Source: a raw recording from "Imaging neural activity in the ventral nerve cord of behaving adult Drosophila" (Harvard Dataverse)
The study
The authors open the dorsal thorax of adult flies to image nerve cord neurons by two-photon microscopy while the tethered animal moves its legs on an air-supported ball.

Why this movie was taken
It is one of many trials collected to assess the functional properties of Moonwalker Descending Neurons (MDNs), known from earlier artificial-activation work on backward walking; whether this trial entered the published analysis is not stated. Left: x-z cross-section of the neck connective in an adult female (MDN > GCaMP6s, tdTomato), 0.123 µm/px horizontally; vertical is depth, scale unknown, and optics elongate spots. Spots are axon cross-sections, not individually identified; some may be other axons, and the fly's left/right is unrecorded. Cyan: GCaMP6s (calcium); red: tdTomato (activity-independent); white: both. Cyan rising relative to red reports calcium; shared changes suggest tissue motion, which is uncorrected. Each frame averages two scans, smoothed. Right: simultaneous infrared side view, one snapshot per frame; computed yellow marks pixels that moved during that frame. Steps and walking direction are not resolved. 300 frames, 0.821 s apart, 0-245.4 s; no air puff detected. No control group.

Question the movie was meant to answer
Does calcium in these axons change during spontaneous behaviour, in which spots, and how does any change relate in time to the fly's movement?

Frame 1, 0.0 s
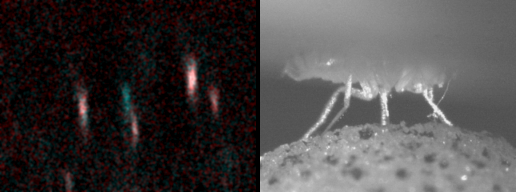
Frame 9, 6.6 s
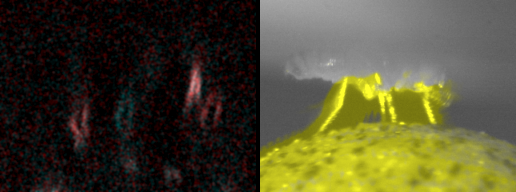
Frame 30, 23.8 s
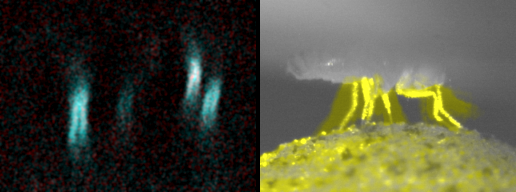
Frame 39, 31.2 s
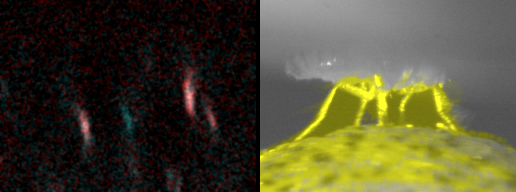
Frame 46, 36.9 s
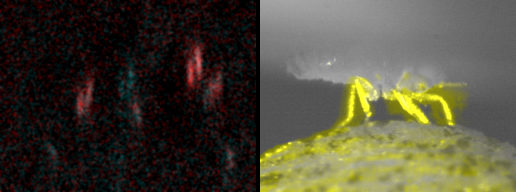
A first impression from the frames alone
Presumed MDN axons hold and gain calcium while the legs do not move. In the frames, GCaMP6s is strongly elevated over tdTomato in three axons at 20.5 s and keeps climbing between 17.2 and 22.2 s with no leg or ball motion marked. The axons are again strongly loaded while the fly stands motionless at 69.8 and 76.3 s. Artificial MDN activation is known to drive backward walking, so high calcium without stepping dissociates natural activity from that output. Inference: the natural firing may be below the stepping threshold, gated downstream, or part of holding or ending a posture. Residual calcium explains some of the signal, but not easily a climb lasting several seconds into the stop.

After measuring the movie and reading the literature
Backward-walking command fibres active in some motionless stops
In one fly, nerve fibres thought to command backward walking kept high calcium through 4 of 7 full stops lasting 5 to 27 seconds, longer than leftover calcium should last, but they were quiet or fading in the other three, and two other flies did not clearly show the same.

First, what could not be tested: spikes, leg force, walking direction and the identity of the profiles. Against a general claim, 3 of 7 full stops in this fly show low or falling calcium, fly 2 falls in its one stop, and none of five bouts in fly 3 is high throughout.

Moonwalker descending neurons make a fly walk backward when switched on artificially. Can their axons be loaded with calcium while the fly does not step? In 4 of 7 full stops of fly 1, over two trials, yes. From 18.1 to 22.2 s legs and ball are still to within measurement, while the calcium ratio climbs from 1.33 at 17.2 s to 1.86, against a baseline of 0.33. The larger step up begins near 14.8 s, while the fly is moving; the stop adds about 40%, and the peak comes as movement resumes. In a second stop, of 23 s, the ratio rises briefly and then declines, staying high throughout.

Leftover calcium does not explain these four. Fast falls in these movies have time constants of 1.4-2.8 s, also at rest. Decay from 17.2 s would leave 0.36-0.62 at 22.2 s. Inferred drive exceeds the movie's median in nearly every still step of the four, and in few or none of a quiet stop.

The climb is less secure than the hold. Only 3 of 7 stops climb, one almost solely in the left profile, and in all three the tissue shifts slowly in depth with the ratio (r = 0.54-0.92). Reference dye is nearly constant, and in other stops the correlation reverses, so I do not think the shift makes the signal, but it may alter its size, and it suggests hidden effort. The ball also creeps in some stops. Standing still is therefore not proof of no motor output; the paper's ascending neurons fire during leg push-down.

Could processing have made this? Each picture is one optical section averaged over two scans, so a projection is not involved and averaging cannot create a 5 s climb. Contrast scaling makes ratios arbitrary, and clipping understates the climb. The excerpt was chosen for its brightness, which is why all stops are counted here.

The nearest paper, the source, reports MDN events before brief backward walking and aligns to fast onsets. In the passages read it does not describe plateaus in standing flies; its traces could not be seen. What is new is limited to sustained signal in some stops of one animal. Spiking is inferred and its behavioural meaning open.

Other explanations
1. Isometric effort, slow pushing or the tail of a backward step, real MDN activity but not 'without output'. For: the tissue shifts slowly during the climbs; the ball creeps 3.8 px over 264-273 and 4.2 px over 84-110, and 11, 3 and 1.7 px over 54-57, all to the right, the backward-walking direction if the head is at the right (inferred); dMANs fire when all legs push down. Against: net creep only -0.5 px in 22-28 and -1.0 px in 177-187. About 0.35.
2. Tissue or focus shift altering the ratio. For: depth shift correlates with ratio in the climbing stops, and a ventral red spot enters in frames 26-28. Against: red nearly constant; the sign of that correlation varies (-0.58 in 83-110, -0.85 in 54-56, -0.98 in fly 2). About 0.15 for the climb, 0.05 for the hold.
3. Residual calcium. Against: decay-only predictions. It fits part of the level on entering each stop, and the falling stops of all three flies. About 0.07 as main cause of the four high stops.
4. Display clipping: red clipping stable, green clipping hides the climb. Below 0.03.
5. Profiles not MDNs: identity unchecked. Co-variation fits the paper's left-right r = 0.93. About 0.1.
6. Chance overlap of slow calcium events with stops. Slowing-triggered rise against circular shifts: main p = 0.094 (4 of 9 rising), 1300 p < 0.001 (5 of 7), fly 2 p = 0.010 (4 of 5, but starting before the stop), fly 3 p = 0.56 (8 of 14); uncorrected. A link to stopping is suggestive in fly 1 only; within-stop persistence does not depend on it.

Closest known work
Nearest: PMC6197219 (source, opened): same neurons, preparation and dataset; MDN events before brief backward walking. What is left as new is only high signal lasting through full stops, in 4 of 7 stops of one fly.
PMC13001486 (preprint, opened): MDN activation with reduced coupling makes flies pause instead of walking backward; artificial, knockdown animals, no natural activity at rest in the part read.
PMC7710706 (opened, keyword passages): MDN targets produce hindleg stance and swing; no natural MDN recording at rest in the passages read.
PMC11446846 (opened, MDN passages): halting neurons co-activated with MDN; FG and BB did not suppress backward walking.
PMC9605690 (opened, passages): descending population imaging; very few encode resting; backward walking not analysed; not MDN-specific.
PMC10076225 (opened, passages): ascending neurons encoding resting, MANs encoding pushing and backward walking; a different class.
PMC11186778 (opened, passages): command-like descending neurons recruit others; no rest recording in the passages read.
PMC6135764 (abstract only, not opened): DNp09 and freezing.

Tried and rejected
Residual calcium by decay-only and deconvolution over tau 1.4-6.0 s: rejected for the four high stops. Saturation, red change, repeated frames: not the cause. Hidden ball motion: negligible in frames 23-28, but present in 54-57 and small in 84-110 and 264-273. Rule 'every stop raises calcium': rejected, 3 of 7 fly-1 stops are low or falling, fly 2 falls, fly 3 p = 0.56. Tissue shift: NOT excluded for the climb. Walking direction by template matching: correlations too low while moving. First registration script failed, rerun in a check.

